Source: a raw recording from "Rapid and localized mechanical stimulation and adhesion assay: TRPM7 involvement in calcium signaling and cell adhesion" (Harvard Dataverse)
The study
The authors vibrate a soft gel beside human umbilical vein endothelial cells (HUVECs) with a glass probe, follow intracellular calcium, and compare gel coatings and, in a separate series, TRPM7 siRNA with non-targeting siRNA.

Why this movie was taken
It is one of many single-field recordings in the gel-coating series (full, low or no fibronectin), and was not selected for what it shows. Here the 20 kPa polyacrylamide gel had 5% of the normal fibronectin and no crosslinker; no siRNA; 37 °C. Left: DIC. Right: same field, YPet/ECFP ratio of the Cameleon calcium sensor (higher = more calcium), log colours: blue 1.5 or less, cyan 2.0, green 2.7, yellow 3.7, red 5 or more. Brightness follows sensor fluorescence; colour in dim areas is unreliable. 40x widefield, about 0.4 µm per pixel (inferred). Thirteen unevenly spaced frames: 0, 30, 60, 90, 120, 201, 206, 216, 225, 235, 265, 295, 325 s. One stimulus (about 207 Hz, probe about 6 µm from the cell edge) falls in the unfilmed gap between frames 5 and 6; the vibration is not filmed and the probe position is not logged. Fluorescence was smoothed and background-subtracted, without bleach or drift correction.

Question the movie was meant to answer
Does the calcium ratio in a cell on this coating change after the vibration and, if so, where and for how long?

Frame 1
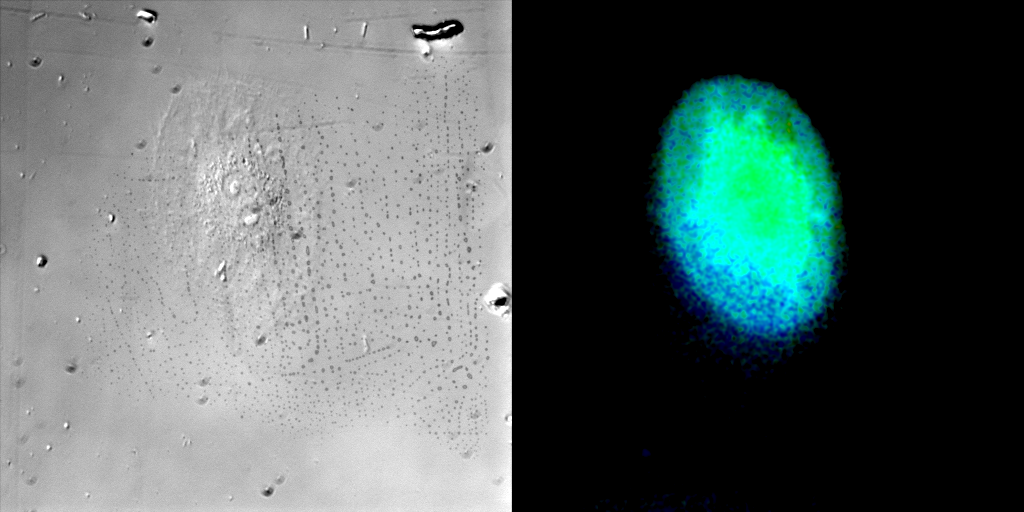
A single human endothelial cell, with no neighbour touching it, is resting before the stimulus. In living endothelium such cells hold cytosolic calcium near 100 nM by pumping it out across the plasma membrane and into the endoplasmic reticulum. Stretch can break that balance by opening membrane channels, with TRPM7 the candidate tested elsewhere in this study, or by triggering IP3-driven release from stores. Calcium binding folds Cameleon and raises FRET, hence the YPet/ECFP ratio.

The experiment asks how gel strain reaches that machinery. Integrins gripping fibronectin normally pass substrate motion to actin and the membrane. Here ligand is sparse and not crosslinked to the gel, so the coupling is probably weak, although the cell may add fibronectin of its own.

The cell has nonetheless spread into a broad, thin oval around a granular, organelle-rich centre, so it has found some adhesion. Its ratio is low, about 2 over most of the body and slightly higher, perhaps 2.3 to 2.5, around the centre, with no local hot spot or wave front. The central rise could be a real gradient, but the thin margin gives too little sensor signal to trust its lower values. One frame cannot show whether this baseline is steady.

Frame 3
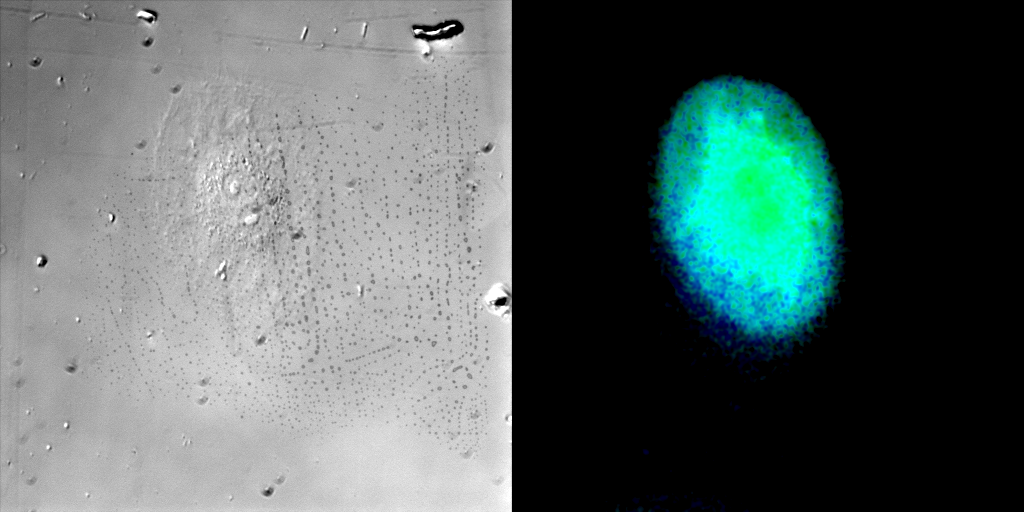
The cell holds its calcium at rest over the first minute: leak into the cytosol and removal by the plasma-membrane and ER pumps appear balanced. In all three samples the Cameleon ratio stays near 2 across the body, and no spot, wave or cell-wide rise stands out from the pixel noise. Small differences toward the lower, dimmer end are too weakly lit to count as calcium changes.

The slightly higher ratio persists in the same place, over the rounded nuclear or perinuclear structures seen in DIC. This persistence argues against a passing calcium puff. It probably reflects something fixed, such as local cell thickness, sensor environment or autofluorescence, though a standing gradient is still possible.

The cell also keeps its spread outline, with no sign of retraction or detachment from the sparse ligand. Unstimulated HUVECs can fire spontaneous calcium spikes; none is caught here, but samples about 30 s apart could miss a brief one.

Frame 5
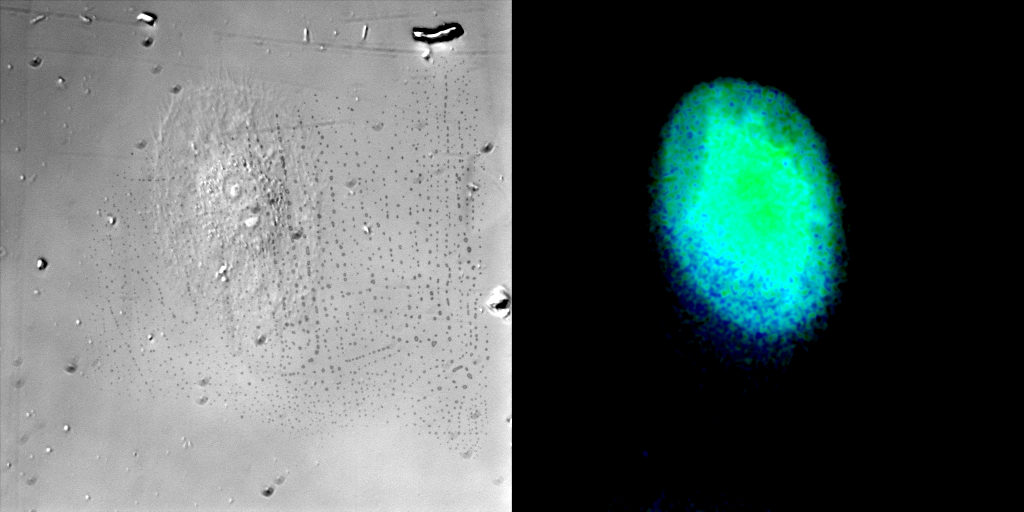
The cell reaches the end of its pre-stimulus period still at resting calcium, with influx and leak matched by pumping into the ER and out of the cell. The Cameleon ratio stays near 2.2 around the centre and 2.3 to 2.4 over the central patches, within about 2% of its values in the first minute, with no spike, wave or new hot spot. The thin, dim pole beyond the centre is the least steady region: it reads about 1.9 at the start, just under 2.0 at 90 s and about 1.94 at 120 s. That wander of roughly 5% has no lasting direction. A very small calcium change there is possible, but low sensor signal or a slight focus change, suggested by the sharper DIC texture at both ends of the cell, could explain it equally well.

The cell keeps its spread shape and footprint, so its adhesion to the sparse ligand is holding. By the recording schedule this is the last frame before vibration. A response should therefore stand out as a clear departure from this nearly flat baseline, although the stimulus and any very early transient fall in the unfilmed gap.

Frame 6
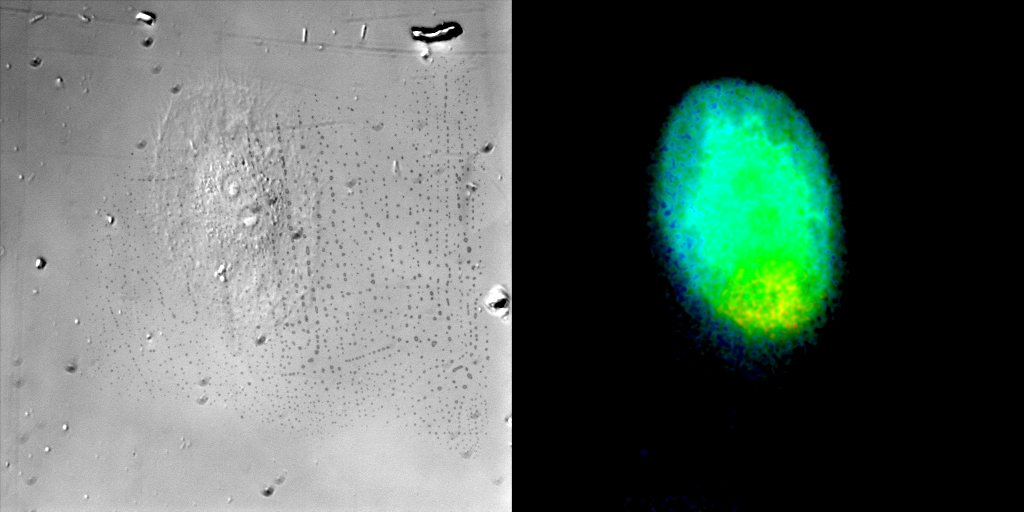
The cell now has a strong calcium rise confined to one end. The recording schedule puts this frame at 201 s, making it the first after the vibration. In the thin cytoplasm at the pole beyond the organelle-rich centre, the Cameleon ratio climbs from about 2 or less to roughly 3 to 3.7, highest toward the margin. It grades back to near baseline around the centre, and the opposite end barely changes. This is far above the earlier drift, and bleaching or refocusing would not normally pick out one pole.

Calcium probably entered through strained membrane channels or left nearby ER stores there, while buffers and pumps limited its spread. It could equally be a wave just starting or the remnant of a wider rise. The affected pole may have faced the probe, but its position is unknown, and a spontaneous event remains possible. The cell's outline holds, without evident retraction or detachment, so gross damage looks unlikely, though a small membrane wound cannot be excluded.

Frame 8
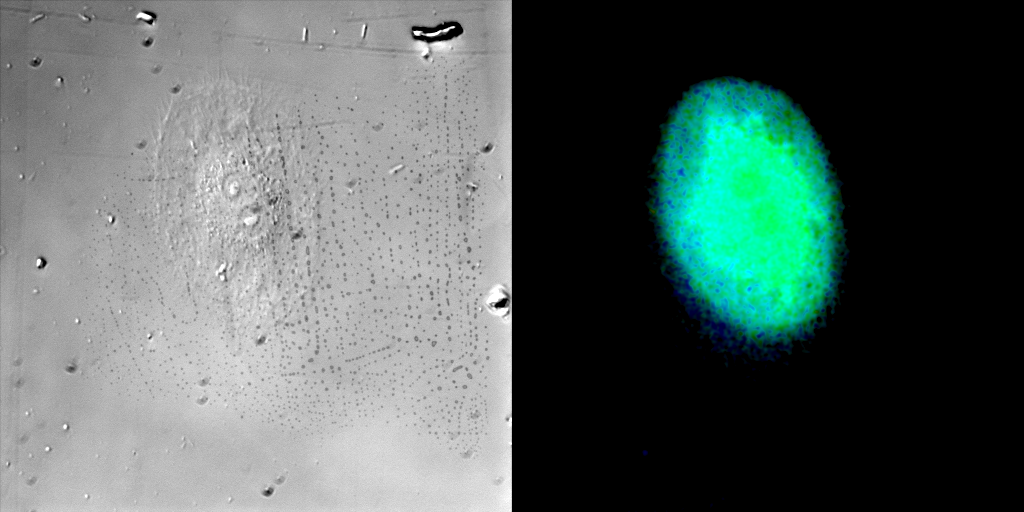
The cell first lets its calcium signal widen, then clears most of it (201 to 216 s by the recording schedule). In the first 5 s the raised Cameleon ratio grows from about a quarter to over a third of the cell's area. It advances about 5 to 7 µm toward the organelle-rich centre and further along the two flanks. Meanwhile the brightest part of the pole slips slightly, from a median of about 3.1 to 2.9, and the far end stays at baseline. A falling peak with a widening skirt suits calcium spreading by buffered diffusion, perhaps with some continuing entry or weak local release. A self-propagating IP3-driven wave would probably have crossed the cell. In HUVECs vibrated on fully coated gels, emptying the ER stores or blocking phospholipase C left mostly local responses near the probe [PMC3203865], so a local rise can arise without strong store amplification.

Over the next 10 s the pole falls to about 2.2, level with the centre but still above its resting 1.9 to 2.0. About four-fifths of the ratio rise has gone, a half-time of roughly 5 s. Such a fall requires calcium entry or release to have largely stopped, with plasma-membrane and ER pumps, perhaps helped by mitochondria, removing the excess. A persistent membrane wound is therefore unlikely, though a small, quickly resealed one is possible. The unchanged outline shows no contraction or detachment. The source of the calcium remains unresolved.

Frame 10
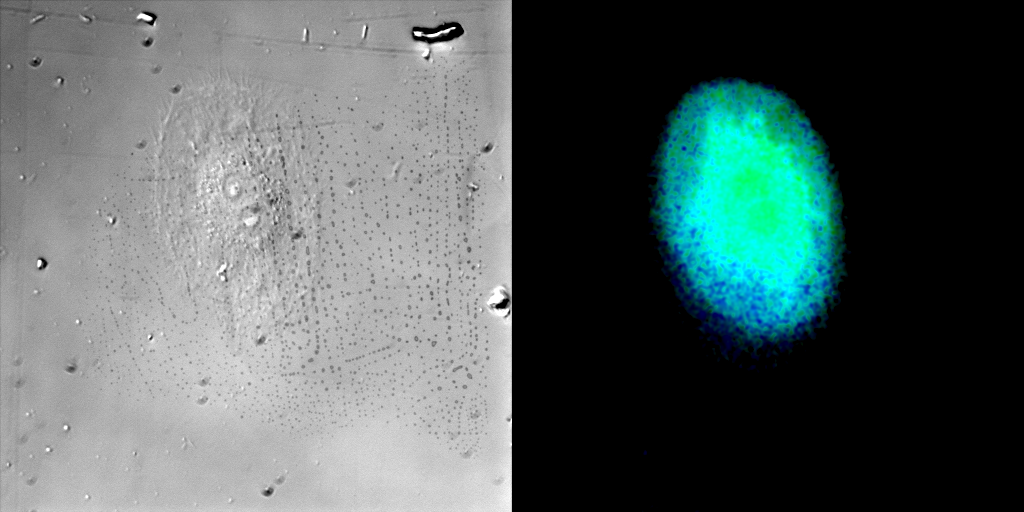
The cell finishes clearing calcium from the responding pole and then settles (216 to 235 s by the recording schedule). The pole's Cameleon ratio falls from about 2.2 at 216 s to about 1.9 at 225 s, its pre-stimulus level, and is unchanged at 235 s, so the last fall takes 9 s or less. The whole cell now reads about 1 to 2% below its pre-stimulus ratio, including the end that never responded. A shift this small and this general is more likely bleaching, background or focus than a true calcium undershoot.

The plasma-membrane and ER pumps have probably removed the remaining excess, and influx or release is too weak to sustain a plateau. No second rise appears, which argues against lasting store-operated entry or a persistent membrane leak. The pole reads lower than the centre, as this dim, thin region did before the stimulus. The cell keeps its spread outline.

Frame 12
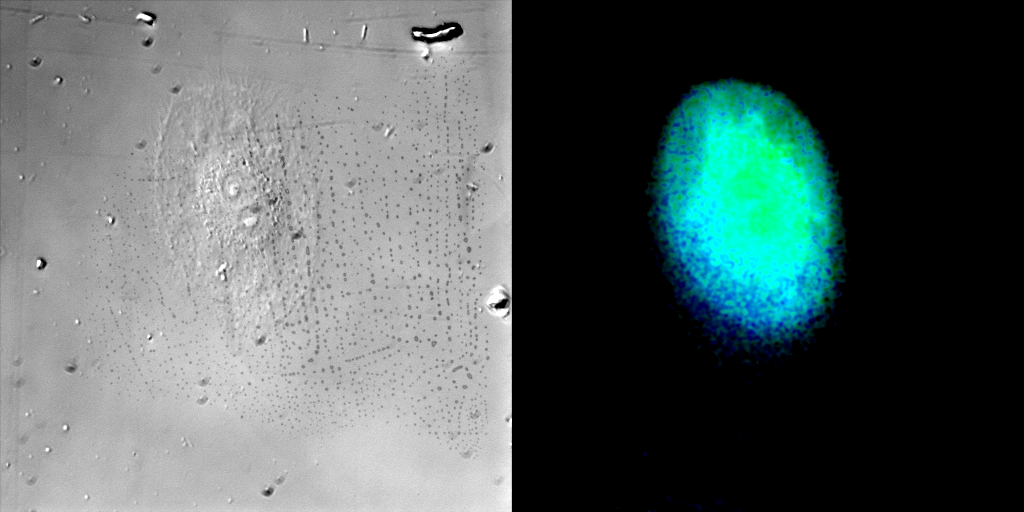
The cell stays at resting calcium for another minute (235 to 295 s by the recording schedule), so the pumps again balance leak and no second response appears. Its Cameleon ratio holds near 2.2 around the centre and at about 1.9 over the pole that responded. This argues further against a lasting leak or sustained store-operated entry. Repetitive IP3-driven spiking, common in stimulated endothelium, is also not seen, although the samples 30 s apart could miss a transient as short as the first.

No part of the cell changes by more than about 2%. The central patches and the centre around them are flat, the responding pole is about 0.03 lower, and the opposite end is about 0.02 higher at 295 s. These differences are within the scatter seen before the stimulus and carry no calcium signal. The cell keeps its spread outline and granular centre, so neither delayed retraction nor blebbing suggests injury.

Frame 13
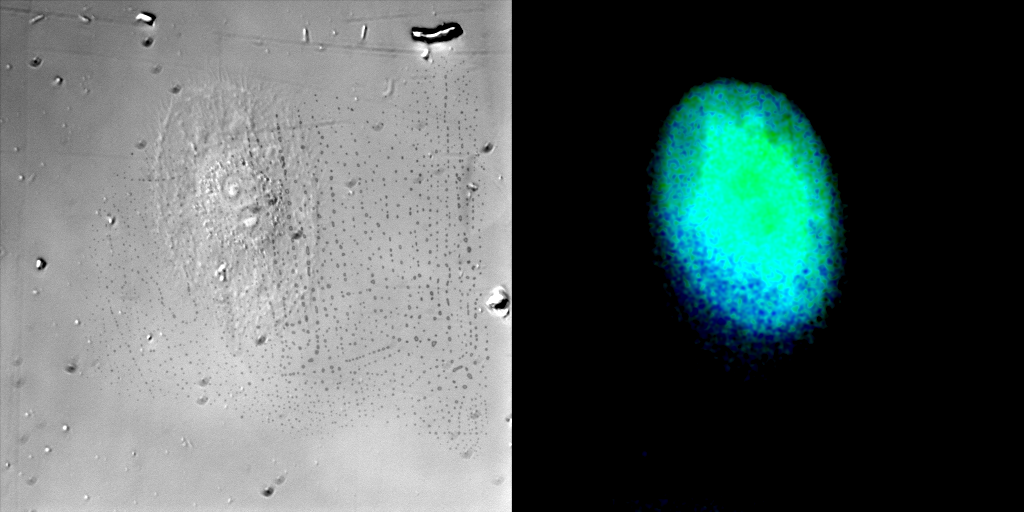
The cell ends the recording at resting calcium, about 100 s after the responding pole returned to baseline, with no second response sampled. Its Cameleon ratio is about 1.9 at that pole, 2.2 around the centre and 2.3 over the central patches. The centre is about 1% higher than in the previous sample but still slightly below its pre-stimulus level. It therefore gives no sign of delayed store release.

Overall, this cell shows a brief calcium rise at one pole, gone within about 24 s of its first appearance; its onset and true peak may lie in the unfilmed gap. Sparse, uncrosslinked fibronectin therefore need not abolish a response, if the vibration caused this one. One cell cannot show that, nor separate channel entry, including TRPM7, from store release. The preserved spread outline indicates that adhesion survived and gives no sign of gross injury.

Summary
A resting endothelial cell keeps cytosolic calcium low by pumping leaked calcium into the ER and out across the plasma membrane. Strain can upset that balance through membrane channels or store release, and calcium binding then raises the Cameleon ratio. From 0 to 120 s this isolated cell stayed at rest, with a ratio near 2.2 around its centre, 2.3 to 2.4 over two central patches and 1.9 to 2.0 at the thin pole beyond. At 201 s, the first frame after the vibration, that pole read about 3.1, reaching about 3.4 locally, while the opposite end did not change. By 206 s the rise had advanced about 5 to 7 µm toward the centre and further along the flanks, as its peak slipped slightly. It had fallen to about 2.2 by 216 s and reached baseline by 225 s. Pumps, perhaps with mitochondria, probably removed the calcium once entry or release subsided. No second rise was sampled through 325 s; the cell read only about 1 to 2% below its starting ratio, probably for optical reasons. It stayed spread throughout, with no evident retraction or blebbing.

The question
The movie answers this partly. The ratio is raised after the vibration: the flat frames at 0 to 120 s contrast with those at 201 and 206 s. The response lies at one pole. At 201 s the average rise is about 0.8 in the responding third of the cell, 0.1 in the middle third and nil beyond. It is decaying at 216 s and gone at 225 s, with no recurrence to 325 s. The visible response therefore lasts between 15 and 24 s, but its onset, true peak and earlier extent may fall in the unfilmed gap from 120 to 201 s. Causation is likely but unproven. In four of five other recordings checked, on low, full and no fibronectin, a local rise also appears in the first frame after the gap and in the same half of the microscope field, as expected if the probe approached from there. The fifth, on low fibronectin, shows no clear response. The fully coated cell also had a local raised patch before its stimulus, so spontaneous events may occur. One cell cannot establish the coating's effect or the calcium source.

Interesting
First, the calcium rise stayed polar instead of becoming a cell-wide wave. In an earlier study with a similar probe on fully coated gels, 80% of HUVECs responded globally and 20% locally. Removing external calcium abolished most responses, whereas emptying ER stores, blocking phospholipase C or inhibiting myosin light chain kinase left mostly local ones [PMC3203865]. This cell's pattern therefore fits channel entry with little store amplification, perhaps because sparse ligand transmits less force. I am fairly sure of the pattern from 201 s onward, but not of the mechanism. Logged probe positions, continuous imaging, calcium-free medium and store depletion would test it.

Second, two central patches of slightly higher ratio match two rounded DIC structures, each about 13 µm across with a nucleolus-like body, and persist throughout. The cell is probably binucleate. The single nucleus of a fully coated cell also reads slightly above its surroundings at rest, so the offset is more likely a property of the sensor or optics in nuclei than a calcium store. A nuclear stain and a calcium-insensitive YPet/ECFP control would help.

Third, fine fibres project from the margin opposite the responding pole and look clearer after the first frame. They could be retraction fibres or filopodia, suggesting polarized adhesion, but a focus change probably explains the added clarity, because texture sharpens at both ends of the cell. My confidence is low; actin and paxillin imaging with traction mapping could test whether adhesion predicts the responding pole.

